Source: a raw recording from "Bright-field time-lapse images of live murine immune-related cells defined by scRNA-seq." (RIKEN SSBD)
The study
The depositors filmed single live mouse cells in bright field, then isolated each with an automated cell picker and profiled it by single-cell RNA sequencing, which gave its type. One set covers three cell lines (T cell, leukemia, hematopoietic progenitor); another covers primary blood CD4+ T, CD8+ T and B cells.

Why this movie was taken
It is one of many recordings pairing a cell's appearance over time with its sequenced type; it was not chosen for a particular event. This cell was assigned to the leukemia line; the three lines were apparently imaged as a mixture (inferred from the file name). Greyscale transmitted light, Nikon Ti2-E, 20x objective, one focal plane, no fluorescent marker; brightness is optical contrast and depends on focus. 30 frames, 1 min apart, 0 to 29 min. The field is a 32 x 32 µm crop, enlarged 4x to 0.08 µm per pixel, with fixed contrast and no frames dropped or averaged. The crop appears re-centred on the cell in each frame (inferred), so travel across the dish cannot be read. No treatment or control is recorded; medium, temperature and substrate are unknown.

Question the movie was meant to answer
What do the outline, shape and internal texture of this cell look like over 29 min, and do they change?

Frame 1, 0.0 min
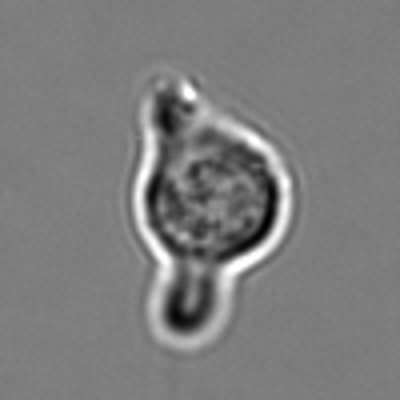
This is a single mouse leukemia-line cell, a blood-lineage cell whose shape is set by the actomyosin cortex under its membrane, by pressure in the cytoplasm, and by a large nucleus that probably fills much of the body. In other leukocytes, local actin polymerisation pushes out lamellar protrusions, pressure inflates blebs where the cortex weakens or detaches, and myosin II contracts the rear into a uropod. With no stimulus recorded, the movie asks how far this cell remodels itself in half an hour before its transcriptome is read.

The cell is already polarised rather than resting as a sphere. Its rounded body, about 10–11 µm wide, carries two extensions at nearly opposite ends. One is a smooth, blunt lobe about 5 µm long, joined by a narrowed neck and lacking the body's granularity, which would suit a cytoplasm-filled bleb or a broad pseudopod that excludes the nucleus and most organelles. The other tapers to a compact, irregular tip with dense and highly refractile spots, perhaps a uropod carrying vesicles, or attached debris. One frame cannot tell front from rear. The continuous outline and finely mottled interior suggest an intact cell; the mottling probably combines chromatin and organelles, which unlabelled contrast cannot separate.

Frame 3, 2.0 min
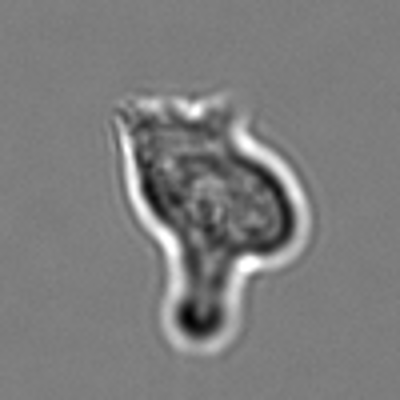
The cell moves toward its tapered end while trailing the smooth lobe, which gives it a likely front and rear. Against the faint fixed texture of the background, the body shifts about 5 µm between 0 and 1 min and the end of the lobe follows by a similar distance. The body thus reaches the place where the tip stood, leaving only a small refractile point, so the tip was probably overtaken rather than pulled back. Active crawling would explain this, though passive drift cannot yet be excluded.

The front is rebuilt just as quickly. A small, faint projection on the flank at 1 min is gone by 2 min, when a ragged, ruffled margin about 10 µm wide spans the end opposite the lobe. Such rapid turnover suits actin-driven lamellar ruffling, though rotation about the long axis could explain part of the shift.

The smooth lobe persists, its neck longer and tapering into the body by 2 min. Blebs in other cells usually retract within a minute or two, so my earlier reading should be reversed: the lobe is more likely a uropod, probably held by myosin II contraction, and the irregular tip was an active protrusion. The body also bulges to one side and its mottling rearranges, suggesting that the nucleus and organelles are being displaced or deformed.

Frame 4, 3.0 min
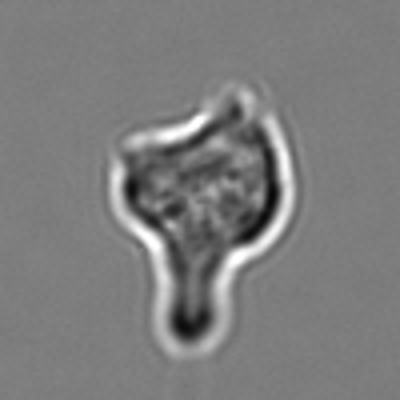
The cell has given up most of its broad front and now protrudes mainly from one corner. Within this minute the ragged margin pulled back to a smooth, slightly concave edge. Only a small ruffled tip, about 4 µm wide, remains at the end of that edge, on the side where the body bulged. This suggests that actin assembly stopped along most of the margin and persisted at one site, while cortical tension drew the rest taut. A tilt of the cell could mimic part of this. My earlier idea that competing protrusions had settled into one broad front was premature, as that front lasted only about a minute.

The side bulge has flattened and the opposite flank has filled out, so cytoplasm, and perhaps the nucleus, probably shifted across the body as the mottling rearranged. The rear lobe and its neck barely changed, which strengthens the uropod reading: the rear is stable while the front keeps being rebuilt.

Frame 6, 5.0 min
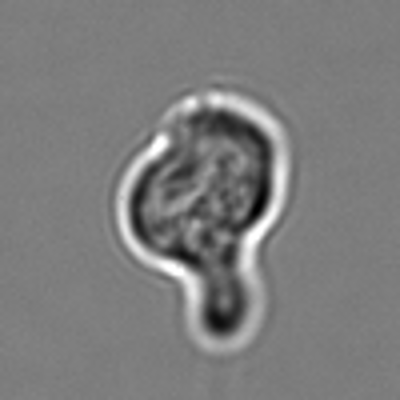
The cell pauses, slips back slightly, then surges forward as a whole, so its polarity outlasts any single protrusion. By 4 min the corner tip is gone and the concave edge has filled out, leaving a smooth body with flattened sides, as if the cortex were contracting all round; against the fixed background texture the cell has moved back about 2 µm. By 5 min front, body and lobe have all advanced about 8 µm away from the lobe's side, a fast step for one minute. A rounded cap, clear of granules just beneath its edge, now forms the front. Its smooth curve suggests a pressure-driven, bleb-like protrusion, whereas the broken, faint margin beside it looks more like thin actin-driven ruffling; this contrast cannot prove either.

A faint, slightly out-of-focus strand runs back from the end of the lobe, clearest at 4 min. It probably is a membrane tether or retraction fibre, such as migrating cells leave in their wake (PMC9786993), which supports the uropod reading.

The lobe's neck is shorter at 5 min and meets the body more abruptly as one flank swells beside it; cytoplasm probably moved from the tapered rear into the body, though tilting could contribute. Coarse granules lie at the neck's base, and oblique bands cross the swollen flank, perhaps a folded nucleus or overlapping membrane.

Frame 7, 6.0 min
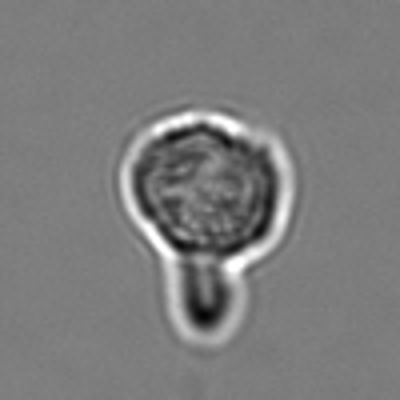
The cell rounds up by drawing its rear forward, rather than by pulling its front back. Against the fixed background texture the front edge still gains about 1.5 µm, while the end of the rear lobe advances nearly 4 µm. The cap seen at 5 min is therefore absorbed as the body catches up with it, and the body is now a compact disc about 11 µm across. Rear contraction by myosin II, with fresh cytoplasm filling in beside the cap, would produce this. The smaller outline need not mean lost volume, because the cell may have become taller. A faint shoulder beside a small notch now interrupts the rim on the flank opposite the earlier broken margin, possibly a new weak protrusion site, though rotation could also move it there.

The rear lobe remains but is now straighter-sided and finger-like, with its bulbous end and waist less distinct. A sharp boundary separates it from the body, and the coarse granules at its base are no longer evident, so organelles probably shifted forward or out of focus. The bands on one flank persist in shorter, broken form, favouring a deformable internal structure or fold over a passing surface ruffle.

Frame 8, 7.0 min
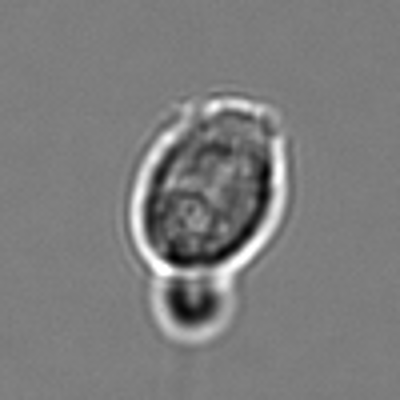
The cell starts a third protrusion at the same end, strengthening the case for a lasting front-rear axis. Within this minute the disc-like body becomes an oval about 9 µm wide and 12–13 µm long, with smooth, taut flanks and a low cap facing away from the lobe. The cap's edge is faint and broken at both corners, as expected of thin, actin-rich membrane. One corner lies near the weak shoulder seen at 6 min, so that shoulder may have been an early protrusion site. Cortical squeezing of the flanks probably helps drive cytoplasm forward, though the body may also have tilted.

The rear lobe has shortened and rounded into a knob about 4 µm across, so this uropod-like end is persistent but not rigid; some of its contents may have entered the body. Inside, the oblique bands have given way to curved boundaries, one enclosing a rounded region near the rear. This could be a nuclear lobe or a vacuole, and such rapid replacement weakens my idea of one persistent fold.

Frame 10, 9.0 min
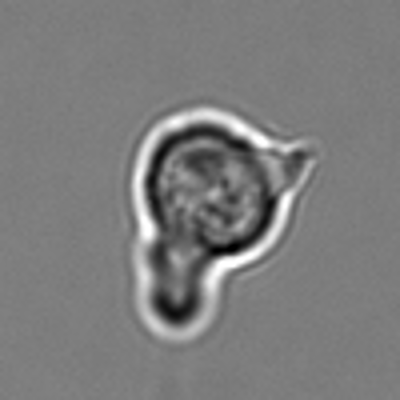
The cell ends its third protrusion and starts a fourth off to one side, so its front is less fixed than I suggested at 7 min. By 8 min the broken-edged cap has narrowed into a smooth, blunt point while one flank bulges. The cap did not withdraw: against the fixed background texture, front and lobe have both advanced about 2 µm, so its thin edges were probably filled in as the cell moved on. By 9 min the body has rounded and a thin, pointed projection, about 4 µm long, extends from the flank toward the front, well off the lobe's axis. Its angular, ruffled tip suits local actin assembly better than a pressure-driven bleb, though cell rotation could explain part of the shift.

The rear lobe lengthens again as the sharp boundary at its base opens, first along one side, leaving a broad neck continuous with the body. Cytoplasm probably flows back as the body contracts, supporting a deformable uropod that exchanges contents with it. A rounded, mottled region fills most of the body, probably the nucleus; its curved border crosses the new projection's base, suggesting that it stays behind while thin cytoplasm advances.

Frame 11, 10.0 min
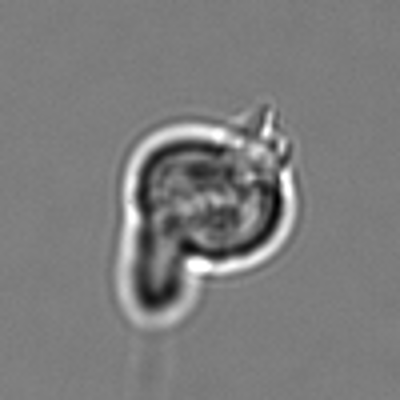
The cell is turning its fourth protrusion into a ruffling front, and that front again lies nearly opposite the lobe. The single pointed projection is gone. In its place a cluster of two or three short, sharp folds, about 5 µm across, breaks the smooth rim. Fine texture reaches inward from their base, as if ruffles overlap the top of the body. Such angular folds suit branched actin assembly buckling thin membrane better than pressure-driven blebbing. In-plane rotation alone would not change the angle between front and lobe, so the off-axis start at 9 min now looks like a temporary deviation, though tilting remains possible.

The uropod-like lobe has lost its bulbous end and waist, becoming a straight finger that runs on from one flank and meets the body sharply on the other. Cortical tension probably reshaped it. The large rounded region is less distinct, with its mottling rearranged, so the nucleus may have turned or been deformed.

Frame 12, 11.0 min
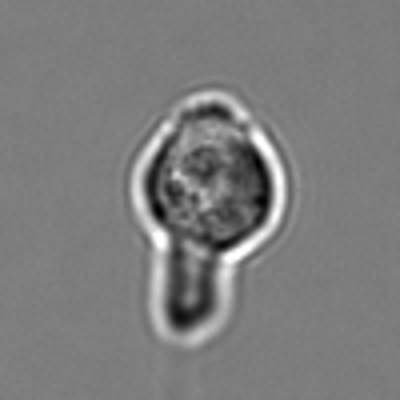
The cell replaces its ruffled front with a smooth, rounded cap and draws itself into a straight front-rear axis. The sharp folds disappear within this minute, and a cap about 6 µm wide now bulges almost directly opposite the lobe, supporting my view that the off-axis start was temporary. Its even curve and notched shoulders suggest cytoplasm pushed through a locally weakened cortex, as in a bleb. A broad actin-filled pseudopod or a change in viewing angle remains possible. Like the cap at 5 min, it suggests that this front can switch between ruffling and pressure-driven bulging.

The body's flanks taper towards the cap, so cortical tension probably helps squeeze cytoplasm forward. The uropod-like lobe stays long and finger-like and now joins the body at its rear midline. Against the fixed background texture, the lobe's end moves less than 1 µm while the body shifts about 3.5 µm forward and to one side, so the body swings over a nearly stationary rear rather than the lobe migrating across it. The rear is perhaps held by adhesion or its trailing strand. A curved boundary again separates the lobe from the coarse, mottled body, suggesting that the nucleus and most organelles stay out of both the lobe and the cap.

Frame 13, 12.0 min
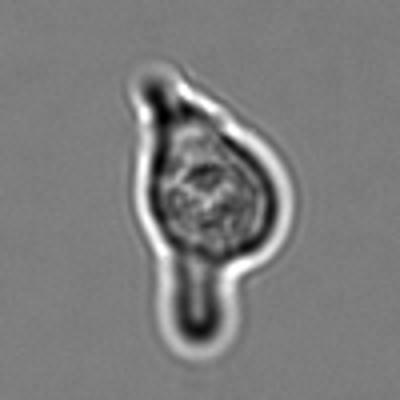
The cell gives up its broad cap and concentrates protrusion into one narrow finger at a front corner, stretching from about 20 to 24 µm end to end. The rest of the cap's margin is now a straight, slanting edge, so cortical tension probably pulled it taut while local actin assembly, or cytoplasm squeezed through a narrow gap, extended the finger. Its smooth, rounded tip lacks the sharp folds seen at 10 min, so its driving force stays uncertain, and its blurred outline may mean that it lies above or below the focal plane. The corner tip at 3 min also followed the loss of a broad front, suggesting that this cell repeatedly narrows its protrusion to one site.

The body becomes a teardrop, with a rounded, mottled region about 8 µm across, probably the nucleus, lying toward the uropod-like lobe. Smoother cytoplasm fills the tapering front, as if the nucleus lags behind. The lobe keeps its length and position, though its tip is rounder, so the rear again outlasts the remodelled front.

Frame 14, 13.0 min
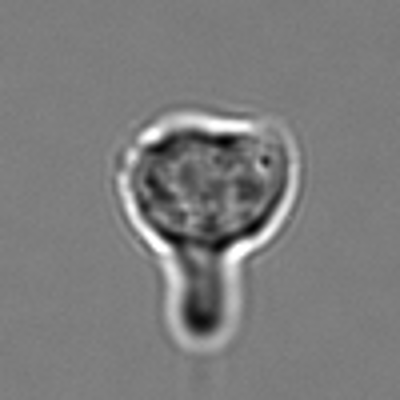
The cell moves up into its narrow finger and spreads there, rather than abandoning it. Against the fixed background texture the whole cell advances about 7–8 µm within this minute, in the finger's direction. The new front lies about 3.5 µm beyond the finger's former tip, while the end of the rear lobe comes forward nearly 8 µm. The cell shortens from about 24 to 20 µm mainly because its rear catches up. Cytoplasm probably poured into the finger and widened it as myosin II contracted behind, so this protrusion led a productive step; a passive tug by moving medium is less likely but not excluded.

The front is now a flat, slightly wavy edge. One corner bulges with a smooth, faint margin, perhaps a weak bleb or thin lamella, while the opposite shoulder has a broken, beaded rim that may be ruffling. Coarse mottling fills the widened body, and the rounded, probably nuclear, region has lost its clear border, so the nucleus may have spread or moved forward with the rest. A compact granule, possibly a vesicle or lipid droplet, appears by the bulging corner, though it may only have come into focus. The uropod-like lobe keeps its length and basal boundary, with a slightly flared neck.

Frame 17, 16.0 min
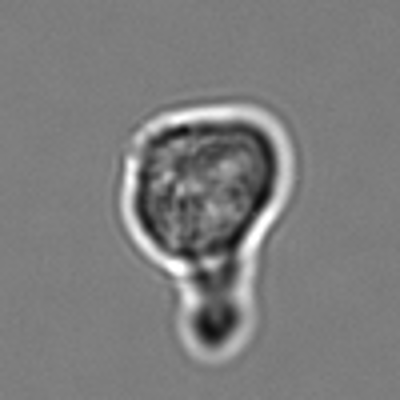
The cell stops advancing and reworks its front while its uropod-like rear is pinched back into a knob. By 14 min the whole cell has slipped back about 3 µm against the fixed background texture, and a cluster of small, sharp folds, about 6 µm across, breaks the front margin beside the shoulder that was beaded at 13 min. That shoulder was therefore probably an emerging actin-rich site. The new folds bring no forward travel, perhaps because they gain no grip on the substrate. By 15 min the folds are gone and a smooth, notched cap bulges nearby, repeating the switch from ruffles to a bleb-like front. Mottling extends into this cap, so some organelles may enter it. By 16 min the shoulder beside the cap has filled out to the same level, so the front becomes a broad, smooth edge with one small break at a corner, while its most advanced point hardly moves.

At 15 min the mottled, probably nuclear, region shifts to one side while coarse material gathers near a cone-shaped neck, suggesting that body contents are briefly displaced rearward. By 16 min mottling fills the body again. The lobe regains its bulbous tip and waist, probably through cortical constriction, although tilt could contribute.

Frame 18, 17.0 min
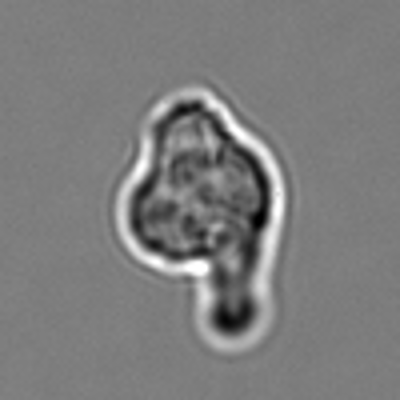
The cell narrows its broad front into a lobe while its body settles back and to one side, so this is a loss of front width rather than a new advance. The most forward point does not gain ground against the fixed background texture, and the cell stays about 21 µm long with an unchanged outline area. Instead the shoulder away from the broken corner disappears, leaving a rounded lobe about 5–6 µm across, set off by a concave shoulder on one flank and a shallower one on the other. The body centre shifts about 2.5 µm rearward and nearly 2 µm sideways. Cytoplasm therefore probably moved back from the vanished shoulder as the cortex there tightened, while the smooth, unbroken rim of the remaining lobe leaves its support, pressure or actin, uncertain.

Pale, streaky cytoplasm fills the lobe, while coarse blotches lie behind a curved border, probably the nucleus. The rear body bulges to one side and meets the neck of the uropod-like lobe at a sharp step, as the neck's waist opens along that side; the other flank runs straight into the neck, where curved striations suggest material being drawn through or membrane folding. The rear constriction was therefore brief, although rolling could contribute to this asymmetry.

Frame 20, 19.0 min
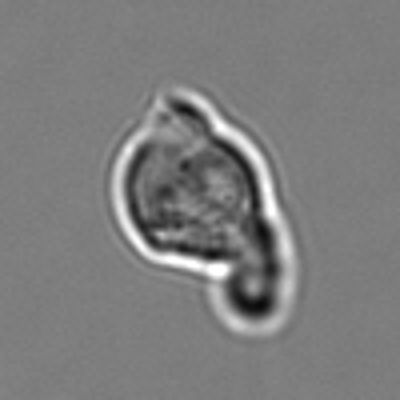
The cell loses its front lobe and slides backward, then protrudes again without regaining the ground. By 18 min the lobe is gone and the cell has shortened from about 21 to 19 µm, with a broad, smooth body. Against the fixed background texture the front falls back about 5 µm and even the end of the uropod-like rear moves back about 3 µm, so this is a true slip as well as a change of shape. Lost grip at the front, recoil of a rear tether or passing flow could each cause it. By 19 min a cap about 5 µm wide restores the length. One side of the cap has a smooth, rounded rim; the other is faint and broken, ending in a sharp tip. Pressure-driven bulging and actin-driven ruffling may therefore act side by side, so my picture of a front switching between them was too simple.

Curved bands inside the body at 18 min give way to a rounded, finely mottled region behind the cap, perhaps the nucleus lagging again. The rear lobe becomes a straight finger, then shortens slightly. It comes to point outward because the body shifts about 4–5 µm sideways while the lobe's end follows by less than 2 µm, so the rear again lags behind the body.

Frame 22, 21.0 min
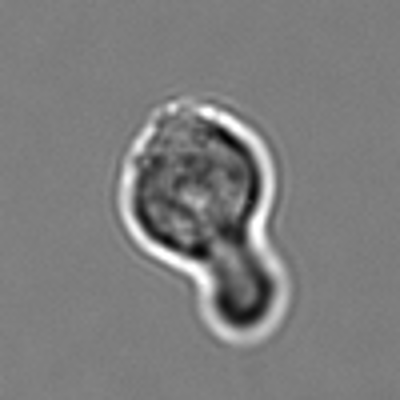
The cell withdraws its cap, then rebuilds its front as a low, ruffled margin rather than another bulge. By 20 min the cap's smooth side has sunk into a rounded body, while a ragged tuft about 2 µm across remains where the sharp tip stood, beside a notched rim. By 21 min the tuft is gone and a beaded, broken edge spans about 7 µm of the front and adjoining flank, with fine texture beneath it. The part that looked pressure-driven therefore collapsed first, supporting two processes side by side. Actin assembly probably spread outward from the surviving site, though the tuft may be only a retraction remnant.

The neck of the uropod-like lobe first opens broadly into the body, with faint streaks running through it, then narrows from both sides as the lobe returns toward the rear midline. Renewed cortical constriction probably pinches it, although rolling could contribute. Coarse mottling still stays out of the lobe, suggesting that the nucleus remains in the body.

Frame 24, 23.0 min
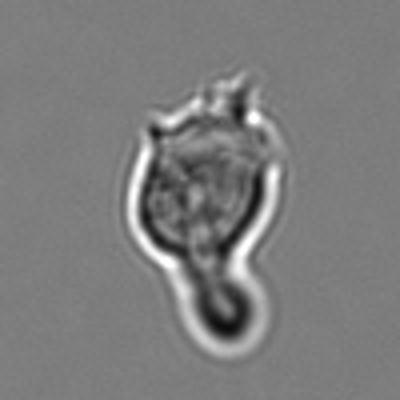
The cell rounds up once more, then surges forward behind one of its broadest ruffled fronts so far. By 22 min the body has spread sideways, the beaded margin has shrunk to a few breaks at one front corner, and the uropod-like lobe has become a nearly spherical knob, probably pinched by cortical contraction. The spread of actin assembly I proposed at 21 min was therefore not sustained. Even so, the cell gains about 2 µm against the fixed background texture, ending its backward slide. By 23 min sharp folds, a spike at one corner and a faint, thin rim at the other span about 11 µm, and the cell has moved about 5 µm further: the front gains 7 µm and the rear about 3.5. This best fits branched actin assembly at several sites that now yields travel, with little sign of the smooth bulging seen in earlier caps.

The cell lengthens from about 20 to 23 µm as its rear body tapers into a cone, since the front outruns the rear. Pale curved bands separate the front from the mottled, probably nuclear, region. Mottling also enters the neck but not the knob, so organelles can probably reach farther rearward than I thought, though a change in focus or tilt could contribute.

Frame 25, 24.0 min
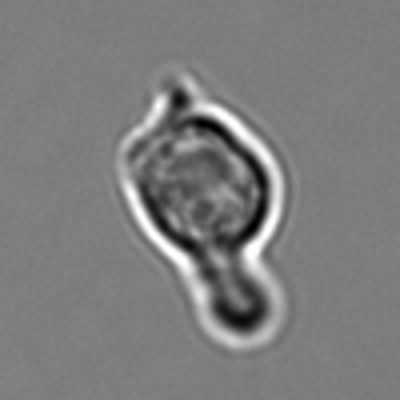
The cell gives up most of its broad ruffled front within a minute and keeps a single small tip, about 3 µm wide and almost directly opposite the uropod-like lobe. The margin that carried the tallest folds is now smooth and taut, so actin assembly probably stopped there and cortical tension drew it flat. The tip's faint, open rim suggests thin membrane, and a pale-edged shoulder with fine bands beside it may be a remnant lamella or a weak bleb. The cell narrowed to one site in the same way at 3 and 12 min. It stays about 23 µm long, so this is a redistribution of protrusion rather than full rounding, though rolling could contribute.

A rounded, mottled region, probably the nucleus, is again outlined behind a pale front crescent. A compact round spot near its rear could be a nucleolus or vesicle, or may only have come into focus. The knob barely changes, and streaks and spots remain in its neck, so some material probably still lies there.

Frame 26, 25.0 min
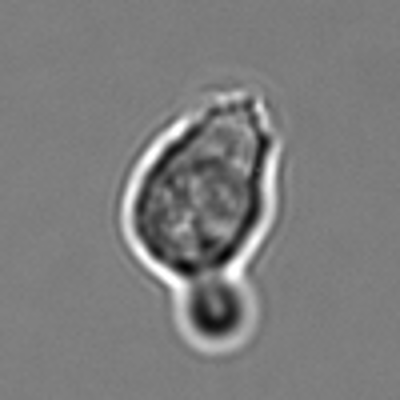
The cell makes its largest step so far, about 9–10 µm forward in one minute against the fixed background texture, and arrives with a broader ruffled front and its uropod-like rear pinched into a sphere. The front gains about 8 µm and the rear slightly more, so the single narrow tip was overtaken by the advancing body rather than simply replaced. A beaded, broken edge with short, sharp folds now spans about 6 µm of a tapering front, extending onto the flank that was smooth and taut at 24 min. Actin assembly has probably resumed there and the rear contracted behind it, a sequence that recalls the step after the finger at 12 min; rolling about the long axis could also swap the sides.

The body becomes a teardrop, shortening the cell from about 23 to 21.5 µm. Pale, finely textured cytoplasm fills the front cone, while a curved border holds the coarse mottling, probably the nucleus, toward the rear. The neck has almost disappeared. Its streaks and spots are gone, and dark granules line the body's base, so cortical constriction probably pushed that material forward, although a tilted knob could hide part of the neck. The round spot seen at 24 min is no longer distinct, leaving its identity open.

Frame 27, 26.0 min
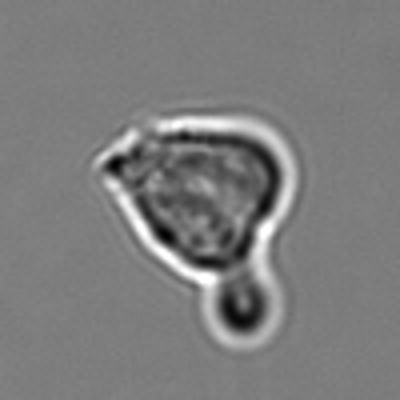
The cell drops the ruffled front it had just rebuilt and protrudes from the opposite front corner, steering well off its long axis. Within this minute the beaded margin is replaced by a smooth, nearly flat edge, and the corner beyond it swells into a rounded shoulder. A pointed, angular tip with a break in its rim now projects to the side, at roughly 120° to the uropod-like lobe. Local actin assembly probably drives the tip while cortical tension flattens the old front. Rolling could swap the sides, but would not readily explain the new triangular outline. As at 9 min, this shows that the rear persists better than the front's direction does.

The cell shortens from about 21 to 19 µm as the body broadens. The pale front cone has gone and mottling reaches the tip's base, so the nucleus or organelles probably shifted forward, or the cytoplasm ahead was redistributed sideways. The knob stays spherical, but its neck lengthens along one concave flank, suggesting that the tight pinch is easing.

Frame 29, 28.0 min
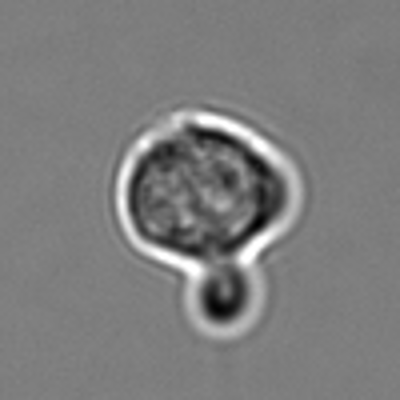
The cell pulls in its off-axis tip, rounds up, then bulges from the opposite flank, so the steering seen at 26 min does not last. By 27 min the body is nearly circular, with only a faint, broken rim at the front corner on the former tip's side, probably the remnant of an actin-rich site. By 28 min the body has widened from about 13 to 15 µm, and a smooth, granule-free bulge stands on the other flank, roughly at right angles to the uropod-like lobe. A dark curved border separates it from the mottled interior. This suits a bleb, with cytoplasm entering as membrane lifts off the cortex; the border could be old cortex or the nuclear edge, and rolling could contribute.

The neck first opens on both sides, with a small spot at its base, supporting my view that the pinch was easing. It then shortens again as the knob sits closer to the body, so the constriction probably keeps fluctuating while the rear itself persists.

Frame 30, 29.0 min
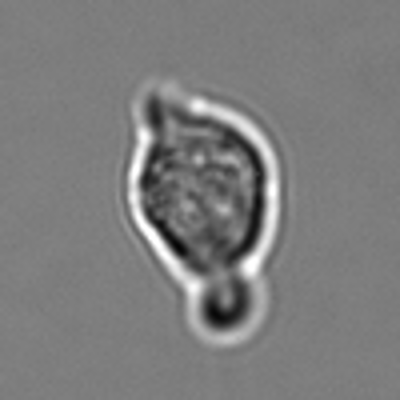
The cell pulls in its side bulge and sends out a tip from the opposite front corner, returning protrusion towards the front. The bulge and its inner border vanish within a minute, leaving a smooth, convex flank. That short life fits a bleb retracted by a rebuilt cortex, though rolling could hide it. The new tip, about 4 µm long with a faint, open edge, rises beside the rim that was already broken at 28 min. The broken rim at 27 min was therefore probably a surviving or renewed actin site, not just a remnant.

The cell narrows from about 15 to 13 µm and lengthens from 19 to about 22 µm, as if cortical squeezing pushed cytoplasm forward. The front gains about 2.5 µm against the fixed background texture while the rear stays put, so this is real extension but not yet a step. Pale bands lie ahead of the coarse mottling, probably because the nucleus lags again. The rear knob barely changes, while the body tapers towards it.

Over 29 min the outline and texture changed almost every minute, yet the uropod-like rear, though reshaped, never disappeared. Measured against the fixed background texture, the cell ends about 37 µm from its start, on the side away from the lobe. The lobe was therefore truly the trailing end, although whether every shift was active crawling remains unproven.

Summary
This leukemia-line cell stays polarised and travels while continually rebuilding itself. Its crop follows it, but faint fixed background texture shows that it ends about 37 µm from its start, trailing a smooth, uropod-like lobe. It advances mainly in bursts (4–5, 12–13, 22–23 and 24–25 min, about 5–10 µm each), slips back about 8 µm and sideways between 13 and 21 min, and stalls after 25 min. The front cycles within minutes through ruffles (2, 10, 23 min), smooth caps or lobes (5, 11, 17 min) and narrow tips (3, 12, 24, 29 min), with rounding between. Several apparent withdrawals (5–6, 12–13, 24–25 min) are the body catching up with its front. Actin assembly, cytoplasmic pressure and myosin-driven tension probably share this work, although none is labelled. The rear changes between knob (7, 16, 25 min) and finger (10–13 min), and often lags when the body swings. A faint strand, probably a membrane tether or retraction fibre, extends behind it, clearest at 4–13 min. The coarse mottling, probably nucleus plus organelles, often lags behind advancing fronts.

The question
The movie answers the question clearly for outline and shape, and partly for texture. The cell has a mottled body with a persistent rear lobe and a changing front, and it remodels almost every minute: tipped at 0 min, oval with a low cap at 7, broad and flat-fronted at 13, ruffled at 23, tipped again at 29. Its length varies between about 19 and 24 µm without a sustained trend. The mottling also rearranges, with curved boundaries at 7 min and pale front bands at 23 and 29, but focus, tilt and rolling contribute, and nucleus and organelles cannot be separated. Travel can be read, though passive drift cannot be fully excluded; volume cannot, and one cell cannot define its line. Of three other leukemia-line recordings, one cell keeps a similar lobe for much of its movie, one trails a similar strand, and one has no lasting rear lobe.

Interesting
1. The rear outlasts every front and trails the net movement. This favours a uropod over a stable leading bleb, which forms the front in other cells (PMC9337749), although an attached fragment dragged behind remains possible. Its trailing position is well supported; its molecular identity is moderately likely. Label membrane, phosphorylated ERM proteins, CD44 and myosin II, and depolymerise microtubules, which left only small, transient uropod-like protrusions in most CCRF-CEM T cells (PMC2808253).

2. Travel comes in bursts, and a narrow protrusion (12, 24 min) twice preceded a step of 7–10 µm, whereas the ruffled front at 14 min came with a slip back. Protrusion may move the cell only when it grips the dish and the rear contracts. Confidence is moderate in the bursts and low in the cause. Image F-actin and membrane every few seconds with interference reflection for contact, and test Arp2/3 or myosin II inhibitors. This would also show whether the smooth parts of fronts, as at 19 min, initially lack cortical actin as blebs should.

3. A weak or broken rim several times preceded a protrusion at or near the same place (6–7, 13–14, 28–29 min). Such sites may retain actin regulators or a thin cortex. Confidence is low, because rolling confuses position and sites were picked out by eye. Track rim breaks blindly in many cells by fast 3D imaging, with an Arp2/3 reporter, against randomised positions.

